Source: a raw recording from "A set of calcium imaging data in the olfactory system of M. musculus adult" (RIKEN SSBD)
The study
In vivo two-photon GCaMP imaging of the adult mouse olfactory system, from sensory neurons to mitral/tufted (M/T) cells, comparing activity under different nasal airflow (natural breathing, artificial sniffing, continuous flow) and during odors at several dilutions.

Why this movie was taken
It is one trial of a series pairing two odors (benzaldehyde, valeraldehyde; both 1:100) with periodic or continuous airflow. This one is labelled benzaldehyde, periodic airflow (about one artificial sniff per 0.6 s); odor, dilution and airflow are inferred from file labels. Filmed: olfactory bulb M/T cells, inferred to be dendrites in glomeruli; GCaMP variant not recorded. Both panels show the same 509 x 24 µm strip. Top: fluorescence (gray). Bottom: dF/F against the mean of 47-52 s, blurred 4 µm: black no change, red +30%, yellow +80%, white +150% or more, blue -25%, cyan -50%. 207 frames, 0.106 s apart, each the mean of 3 scans, cover 47.0-68.8 s of a 76 s recording. Stimulus times are not recorded; odor onset near 54 s is inferred from sampled trials of the series. No motion or bleaching correction; detector offset not subtracted.

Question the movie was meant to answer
Does calcium in the M/T structures change around odor delivery under periodic airflow, and if so where and with what timing?

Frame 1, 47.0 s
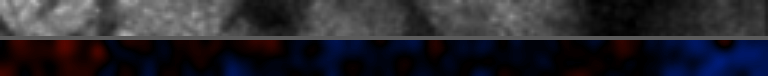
The strip crosses the glomerular layer of the olfactory bulb, where mitral and tufted cells gather their apical dendritic tufts into glomeruli. Each glomerulus normally receives sensory axons expressing one odorant receptor. Glutamate from these axons, relayed partly through external tufted cells, depolarizes the tufts. Calcium then enters through voltage-gated channels and NMDA receptors and brightens GCaMP, while periglomerular and short-axon cells restrain the response. In other work, sensory neurons also respond to airflow pressure, so artificial sniffs alone can pace M/T activity. This trial asks how benzaldehyde adds to that rhythm, and in which glomeruli.

Four GCaMP-rich patches, roughly 65–105 µm wide, are probably separate glomerular tufts, with a dimmer one at the far end. The dark gaps between them probably hold periglomerular cell bodies, vessels or unlabelled neuropil. Resting brightness reflects expression and focus as well as calcium, so the brighter tufts need not be more active.

The tufts are near baseline, about 7 s before the inferred odor onset. The brightest end tuft sits slightly above its 47–52 s mean and the dim opposite end slightly below. These offsets could reflect different sniff phases, spontaneous activity, or noise and small movement, which one frame cannot separate; the dim end is the least reliable.

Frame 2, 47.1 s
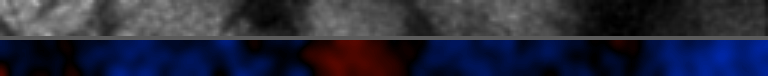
One tuft, the third from the bright end, probably takes in calcium while its neighbours do not. Its GCaMP signal goes from slightly below its mean to roughly 10–15% above it within 0.1 s. The rise fills the tuft and stops near its borders, as expected if the dendrites sharing one glomerulus receive common sensory and external tufted drive. The tufts on either side slip slightly below their means, and the brightest end tuft loses its small excess. A field-wide brightness change would not move neighbours in opposite directions, though slight tissue movement could still contribute.

With odor onset inferred to be about 7 s away, this is more likely spontaneous or airflow-driven activity than a benzaldehyde response. One possibility is that glomeruli peak at different sniff phases. The neighbours' dips could be calcium clearing after an earlier peak, inhibition or noise. Sniff coupling would require the rise to recur about every 0.6 s.

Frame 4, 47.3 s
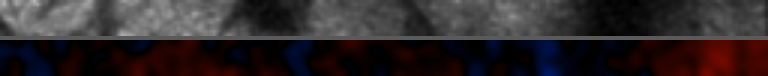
Glomeruli probably reach their calcium peaks at different times rather than all together. The third tuft holds its GCaMP rise for about two frames (0.2 s), then falls close to its mean. Meanwhile the dim end tuft climbs in two steps, from roughly 10–15% below its mean to about 15–20% above it. The second tuft moves from slightly below its mean to slightly above, and the fourth returns close to baseline.

Staggered peaks would fit glomeruli with different sniff phases: in other work, M/T cells of different glomeruli fire at different times within a sniff, set by receptor input and local inhibition. The third tuft's fall, about 10% in 0.1 s, is quick for GCaMP decay, so slight movement or noise may add to it. The dim tuft is similarly uncertain, because few photons make its dF/F noisy. These are still pre-odor fluctuations, and no full sniff cycle has yet passed to test for repetition.

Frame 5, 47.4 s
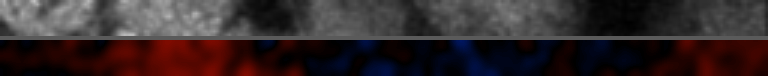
The second tuft now probably takes in calcium. Its GCaMP signal has gone from just below its mean to slightly above, and now to roughly 10–15% above across most of its width, so the rise builds over about 0.2 s and is less likely to be single-frame noise. The brightest end tuft climbs slightly with it, while the third and fourth slip a little below their means and the dim end tuft gives back part of its rise.

The order so far, third tuft, dim end, then second, skips across the strip. This looks less like spread between neighbours than like separately timed sensory drive, probably shaped by local inhibition. A lag of 0.2–0.3 s would fit within one 0.6 s sniff. Still, these changes are small and could include spontaneous activity or slight movement, and they precede the inferred benzaldehyde onset by more than 6 s.

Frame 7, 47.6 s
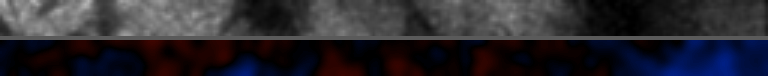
The second tuft's calcium rise now ends: GCaMP stays about 10% above its mean for one more frame, then falls close to baseline, with the brightest end tuft relaxing alongside it. The dim end tuft goes through zero to roughly 10–15% below its mean within 0.2 s, while the third tuft dips by about 10% and rebounds to slightly above.

These swings give the first hint of a repeating cycle. The dim end tuft is back at its 47.0 s low about 0.6 s later, one artificial sniff, and the third tuft's rebound comes about when its next rise would be due. Airflow probably drives sensory axons once per sniff, with calcium clearing and perhaps inhibition lowering the tufts between inputs. One return is weak evidence, however. The dim tuft's fall is fast for GCaMP decay, so noise or tissue movement, which can also be rhythmic, remains possible.

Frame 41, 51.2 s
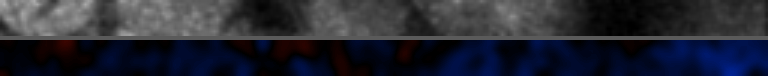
Airflow is probably pacing these glomeruli at fixed, separate phases of each artificial sniff. All five tufts repeat at the sniff period in each of the six sniffs since the opening frames, and in the same order: in the latest, the third peaks at 50.8 s, the dim end at 50.9–51.0 s, then the second at 51.0–51.1 s, with the brightest end tuft rising alongside it. The third leads the dim end by about 0.2 s and the second follows it by about 0.1 s. The fourth ripples only by a few percent, peaking between the third and the dim end. By 51.2 s most tufts are at or slightly below their means.

Such regular recurrence rules out noise and unrelated spontaneous activity as the main source. Tissue movement is also unlikely: the tuft borders stay in place, and in a trial of this series with continuous airflow the same tufts lose the rhythm. Different receptor sensitivity to airflow, latency and local inhibition could set the phases.

Swings remain up to about 10–20% with no sustained change, so this is the pre-odor rhythm against which benzaldehyde can be judged.

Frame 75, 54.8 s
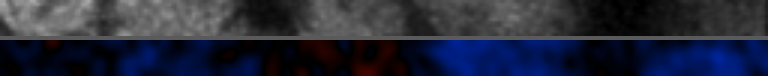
Airflow still probably drives the tufts, and benzaldehyde has not yet clearly added to that drive, although the inferred odor onset near 54 s has passed. The third tuft peaks at 54.4 s, the dim end at 54.5–54.6 s and the second around 54.6 s, with the brightest end tuft rising only weakly. Its peaks at 50.8 and 54.4 s are six 0.6 s sniffs apart, so the pacing has held, with swings still up to about 10–20%.

A thin process beside the third tuft does something new. It brightens in one frame at 53.8 s to roughly 65% above its own baseline, then sinks back over about 1 s. It keeps its place and the neighbouring tufts do not shift, so this is more probably a calcium burst in a single dendrite than sideways movement; a small focus change could still contribute.

The fourth tuft has drifted slowly down by about 4% and sits about 10% below its mean in the last trough. Because the drift began before 54 s, bleaching or focus explains it better than odor-evoked inhibition.

Odor may not yet have reached the sensory neurons.

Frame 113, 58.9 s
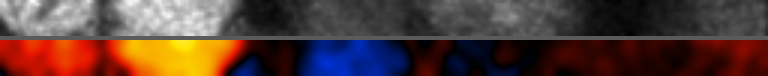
Benzaldehyde probably reached the glomeruli at about 55.0 s and recruited them one after another within a single sniff. The brightest end tuft fills first, from baseline to about 45% in 0.2 s. The second starts 0.1–0.2 s later and reaches about 95–105% by 55.5 s. Both fill to borders that have not moved, so tissue shift cannot explain this; strong sensory glutamate release, amplified by external tufted cells, is likely.

The thin process brightens more than threefold but is back near baseline by 57.4 s, and small patches beside the second and third tufts, probably tufted cell bodies or dendrites, flare for about 1–1.5 s. The fourth tuft rises briefly by about 15%.

The drive then adapts unequally. The second tuft eases to a plateau of about 55–75%, still rippling each sniff but peaking nearly 0.2 s later against the dim end than before. The brightest end tuft sinks from 25–55% to 13–35%, its sniff peaks still clear.

The third tuft is depressed from about 56 s, swinging from some 15% below its mean up to it. Lateral inhibition could do this, but weaker sensory input could too: in other work, suppressed M/T calcium nearly always came with suppressed glutamate input (PMC8059884). The fourth is back around its mean.

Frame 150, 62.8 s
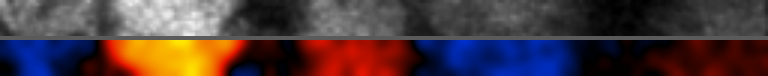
The whole strip switches state at about 61.0 s, probably because odor delivery ends. Until then the glomeruli hold their odor pattern, with the brightest end tuft still swinging 7–25% up in each sniff and the third still depressed. Within about 0.3 s the brightest end tuft loses its excitation and its ripple, and the fourth drops about 10% below its mean. The third leaps from 13% below its mean at 60.7 s to about 34% above at 61.1 s. Such simultaneous changes in opposite directions fit a change of stimulus better than separate adaptation, bleaching or focus drift. A second benzaldehyde trial switches at nearly the same time, and in a continuous-airflow trial the odor-evoked pulsing also stops near 60.5 s.

Tufts excited by odor thus fall below baseline, probably through depressed release, lingering inhibition or adaptation, while the third rebounds. The dim end now takes in calcium in larger bursts at every sniff, 38–46% up at 61.1, 61.7 and 62.4 s and near its mean between, so airflow pacing continues and probably drives it more effectively once odor-related inhibition or competition is gone.

The second tuft alone keeps its calcium, 55–65% above its mean, yet its ripple shrinks from about 18% to a few percent. Persistent excitation or slow clearance could hold it there.

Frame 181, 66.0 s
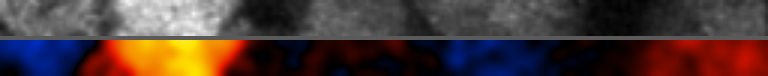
The second glomerulus is probably still excited although odor delivery has probably ended. Its GCaMP stays about 55–65% above the mean, with little ripple and no decline over 3 s. Slow clearance alone, which I left open at 62.8 s, should have let the signal sag, and in a valeraldehyde trial this same tuft loses most of its calcium within about 2 s of the odor. Drive must therefore be renewed. Odorant lingering in the mucus, prolonged sensory firing or persistent external tufted activity could supply it; in other work, glutamate onto M/T dendrites can return only slowly after odor (PMC8059884).

Its neighbours are relaxing instead. The dim end still bursts at every sniff, but its peaks shrink from about 40% to 30%, the last at 66.0 s falling six sniffs after that of 62.4 s. The third tuft loses about half its gain, peaking near 20% early in the interval and near 13% at the end, about 0.2 s before the dim end. Rebound excitation in both is probably fading.

The brightest end tuft is lowest, about 13% down, near 63.2 s, then climbs to about 7% below its mean. This slow recovery fits waning adaptation or inhibition better than bleaching. The fourth stays mostly below its mean.

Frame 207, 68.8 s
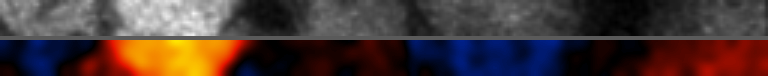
Two kinds of drive probably still coexist here: sustained excitation of the second glomerulus and sniff-paced input to its neighbours. The second tuft holds GCaMP about 55–65% above its mean, with only a small ripple, still without decline nearly 14 s after its rise began and some 8 s after the odor probably stopped. This strengthens the case for renewed drive, though lingering odorant, prolonged sensory firing and persistent local circuit activity remain inseparable.

The third tuft rises weakly at 68.2 s and again at 68.7 s. The dim end follows, peaking about 25% up at 68.3–68.4 s, slipping just below its mean by 68.7 s, and refilling at 68.8 s. The pre-odor order of these two has therefore survived, and both are sinking back toward their pre-odor swings.

The brightest end tuft has returned nearly to its mean, which bleaching cannot explain; waning inhibition or adaptation could. The fourth stays about 5–12% down. Much of that drop came in one step at 61.0 s, so slow bleaching is not its main cause. Linking these changes to benzaldehyde still rests on inferred timing, and the second tuft's recovery was not filmed.

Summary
Mitral/tufted tufts pool sensory and external tufted drive within each glomerulus, while local inhibition restrains them. Before odor, artificial airflow probably paced them. GCaMP swung up to 10–20% at every 0.6 s sniff, in the order third tuft, dim end, second with the brightest end tuft.

At about 55.0 s the brightest end tuft jumps to about 45%, and 0.1–0.2 s later the second rises, reaching about 95–105% by 55.5 s. A thin process and small patches between the tufts flare for 1–2 s, and the fourth tuft rises briefly. The second then eases to 55–75% with a sniff ripple, the brightest end tuft declines, and the third is depressed.

At about 61.0 s all tufts switch together, probably at odor offset. The brightest end tuft and the fourth fall below baseline, the third rebounds to about 34%, and the dim end bursts to 38–46% at each sniff. These changes then fade, least in the fourth. Only the second tuft stays near 60%, with little ripple, to 68.8 s.

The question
Largely answered for this trial. Calcium changes in every tuft, starting near 55.0 s and switching near 61.0 s. The second tuft responds most strongly and outlasts the stimulus; the end tuft is excited, then suppressed; the third is depressed, then rebounds; the fourth is briefly excited, then suppressed; the dim end changes mainly after offset. The regular swings at 47.0–54.8 s supply the baseline.

A second benzaldehyde trial under periodic airflow repeats the sequence. With continuous airflow the pre-odor rhythm is absent, so the rhythm depends on periodic airflow, yet the second tuft's plateau still appears. Valeraldehyde excites the fourth tuft strongly and the second only modestly and reversibly, so the pattern depends on the odor. Stimulus times are still inferred, each comparison is one trial, and an uncorrected offset and bleaching make sizes approximate. The second tuft's recovery was not filmed.

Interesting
1. The second tuft keeps its calcium for at least 8 s after the probable odor offset, while its sniff ripple nearly vanishes. Sensor saturation is unlikely, because the early peak was higher and rippled. Lingering odorant, prolonged sensory firing or persistent external tufted activity could hold it. The persistence is fairly certain, the cause is not. Imaging glutamate or sensory axon calcium alongside M/T voltage would separate these.

2. During odor the second tuft's sniff peaks shift by nearly 0.2 s against the dim end, while the third, dim end and brightest tufts move by less than 0.1 s. Odor may reset phase in selected glomeruli; slower filling of a large calcium load could mimic this. The shift is fairly certain, its meaning weakly. Recording airflow and averaging peaks over repeated trials would test it.

3. The third tuft is depressed by benzaldehyde under periodic airflow and rebounds at offset, yet under continuous airflow the same odor excites it in pulses. Lateral inhibition, or odor competing with airflow drive in the sensory neurons, could explain this. Moderately to weakly sure, with one continuous-flow trial. Imaging sensory axons under both airflows, then silencing periglomerular or short-axon cells, would test it.

